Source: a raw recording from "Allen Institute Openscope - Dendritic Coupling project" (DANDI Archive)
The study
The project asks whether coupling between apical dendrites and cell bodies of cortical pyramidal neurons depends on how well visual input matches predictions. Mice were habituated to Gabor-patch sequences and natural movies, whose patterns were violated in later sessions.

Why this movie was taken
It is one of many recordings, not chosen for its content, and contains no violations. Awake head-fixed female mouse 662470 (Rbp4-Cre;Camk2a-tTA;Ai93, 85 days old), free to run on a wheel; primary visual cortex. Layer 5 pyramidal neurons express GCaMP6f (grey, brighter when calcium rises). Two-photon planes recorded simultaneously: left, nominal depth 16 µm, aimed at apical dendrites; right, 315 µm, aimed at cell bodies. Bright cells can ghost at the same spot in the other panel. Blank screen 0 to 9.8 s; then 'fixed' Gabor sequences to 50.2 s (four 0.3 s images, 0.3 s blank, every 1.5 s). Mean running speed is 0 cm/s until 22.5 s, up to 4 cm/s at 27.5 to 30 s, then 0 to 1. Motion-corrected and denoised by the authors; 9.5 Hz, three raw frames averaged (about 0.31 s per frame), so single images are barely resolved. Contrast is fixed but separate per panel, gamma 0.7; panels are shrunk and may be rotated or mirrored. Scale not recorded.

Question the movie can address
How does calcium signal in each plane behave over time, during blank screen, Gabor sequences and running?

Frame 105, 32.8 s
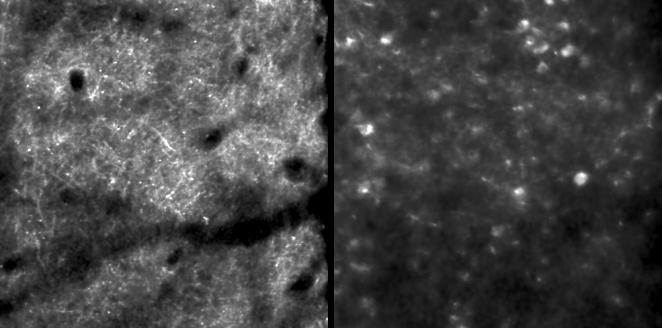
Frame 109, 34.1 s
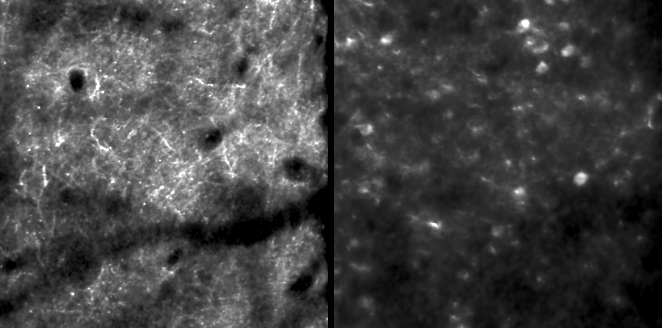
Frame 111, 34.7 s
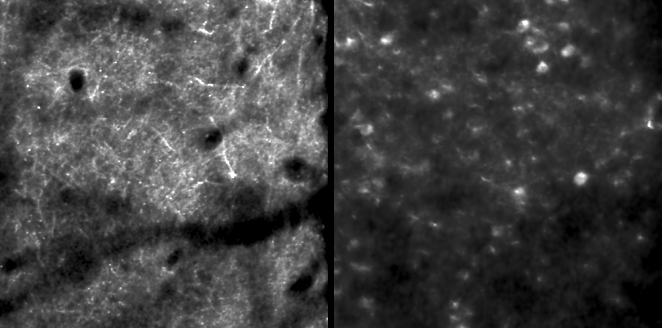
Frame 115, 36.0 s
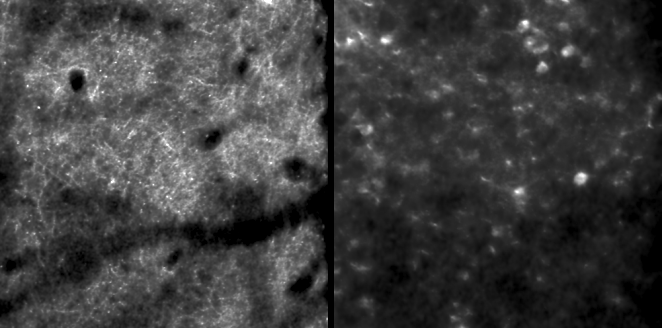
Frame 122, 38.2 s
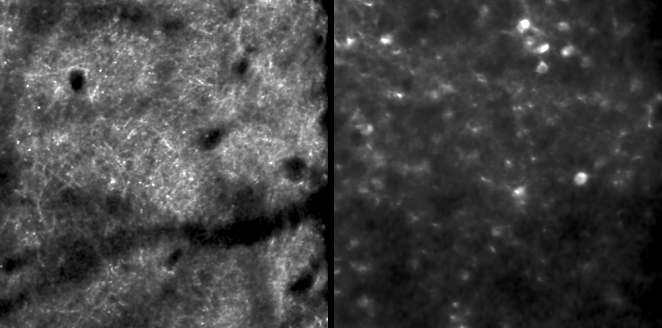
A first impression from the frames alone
A subset of tuft branches refires after about 3 s, each time with the same deep marginal process. Seen: branches active around 37.2 to 37.6 s were nearly all active at 34.4 s, while the knobbed process past the central vessel and the long, thin one near the lateral vessel stay dark the second time. The deep marginal process is bright in both events. Inference: the repeated set acts as one unit, probably one tuft, and the deep process may be its trunk or another dendrite. The dark remainder could be a second tuft recruited only once, or a compartment of the same tuft that failed the second time. The second reading would mean variable invasion of the tuft. A deep marginal structure is also lit at 36.0 s, before the tuft rise at 36.6 s. If it is the same process, it can be active without, or ahead of, its supposed tuft.

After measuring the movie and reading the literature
Some dendrite branches refire with one deep partner
In one awake mouse, a set of surface dendrite branches lit up twice, 3 s apart, each time with the same deep structure, while interleaved branches joined only the first time and more likely belong to another neuron.

What could not be tested comes first: no structural trace, no full session and no raw version of this movie were available. Which branches belong to one cell is therefore inferred.

What is seen. Between 33 and 38 s, after a slow bout of running, 8 of 8 traced layer 1 segments (set A) fire at 34.4 s and again at 37.5 s, both times with a bright process at the margin of the deep plane (M). Five of five other pieces, including the knobbed and the long thin process, fire only at 34.4 s; at 37.5 s they are at 0.05 or less of their earlier size while A segments keep 46-90% and M is unchanged. Neither plane shows the other's structure at the same place, and the image does not shift. A and M correlate at 0.98, but only 0.31 outside the cluster of events, and two A segments have small peaks without M. So A and M are probably one cell (0.75), not certainly.

The dark remainder. I favour a second, overlapping tuft recruited once (0.65) over a compartment that failed (0.2). The five pieces form a wide arbor crossing A, and a different small deep spot fires with them alone. That spot is weak evidence, because one shared event is expected by chance. Connecting segments with intermediate values and a common onset frame speak for the single-tuft reading.

Early activity of M at 36.0 s is not supported. In all three denoised movies isolated events carry a faint skirt starting about 3 s before the peak, which calcium could not produce; the one undenoised movie lacks a comparable one. Summed tails reproduce M at frames 112-117 to within about 0.012, although the same sum, with hand-set sizes, misfits the rise at frame 109. Averaging three frames hides onset order below 0.3 s, and display clipping inflated my first ratios. Neither could produce the all-or-none difference between A and K.

What the reader missed. A smaller event at 33.3 s takes M to 39% of its 37.5 s size. Four of 8 A segments join clearly, two weakly, two hardly or not. If they are siblings, a weak event invaded part of the tuft. A third cell or indicator nonlinearity would look the same.

Known and new. In reconstructed V1 layer 5 cells, PMC6974354 reports highly correlated tufts, rare small branch-specific events, amplitude-dependent attenuation towards the tuft, and the risk from crossing dendrites. What is left as new is one simultaneous two-plane example in one mouse. Offset deep-tuft partners firing three times together appear in 1 of 3 other movies, from the same mouse. No paper on this dandiset was found.

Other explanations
1. One tuft whose K compartment failed at the last event. For: same onset frame, continuous-looking stub. Against: all 5 K pieces over a wide arbor at 0.05 or less while M is unchanged and A segments keep 46-90%. 0.2.
2. Graded invasion inside A at the small 33.3 s event: 4 of 8 segments clear, 2 weak, 2 absent, with M at 39%. K cannot contaminate it, being silent in that event and in the 37.5 s comparison event. Untested: whether the 8 segments are siblings. A third cell that fired with A only at 34.4 and 37.5 s, or indicator nonlinearity, would look the same. 0.3, compatible with the main account.
3. M is a different cell co-driven with A. For: only three events in 4 s, r 0.31 outside them, peaks of A4 and A2diag without M. Against: matched peak frames in all three. 0.25.
4. Crosstalk or in-plane motion: rejected, under 0.03. Axial motion was not measured directly.
5. Locking to the Gabor cycle: phases 1.0, 0.6 and 0.66 s of 1.5 s; three events cannot test it.

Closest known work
NEAREST: PMC6974354 (Francioni 2019; opened, passages read). Awake mouse V1 L5, sparse label, reconstructed cells: tuft branches correlate at r 0.92, branch-specific transients are under 3% and of smallest amplitude, and small proximal events attenuate towards the tuft. Same: a deep structure and many branches fire together, and a smaller event reaches fewer branches. Differs: dense label, no reconstruction, two planes recorded simultaneously about 300 µm apart (nominal). It also warns that overlapping dendrites can mimic local events. Left as new: only this unreconstructed example.
PMC13537764 (opened, passages read): dense L5 tuft imaging in frontal cortex; dense label precluded tracing; global, hemi-tree and local events all possible.
PMC10860604 and PMC10192216 (opened, passages read): same stimulus family and line, single planes; the latter suggests that its dendritic segments include independently active segments of the same neurons.
PMC8979587 (not opened, abstract only): back-propagating spikes fail to evoke calcium in specific L2/3 branches.

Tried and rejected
Same-place crosstalk and in-plane motion: absent. Ratios on all pixels replaced by unsaturated ones, which lowered A1horiz at the first event from 0.39 to 0.19 of its main size and the last-event A ratios from 0.75-1.07 to 0.62-0.90 for the six main segments. Correlations without high-pass made K look coupled to A (r 0.73-0.81), through the shared main event and the skirt. K's rise at 30.0 s (frame 96) has the shape of a short curved process crossing K, and the other K pieces stay dark; V's small peaks at frames 47, 70 and 87 also lack the other K pieces, which is either overlap at V or evidence that the K set is not one unit. Vlow and lower-vertical ROIs were dropped because other dendrites cross them. D2 is kept only as weak support. Searches for the denoising method's paper failed.

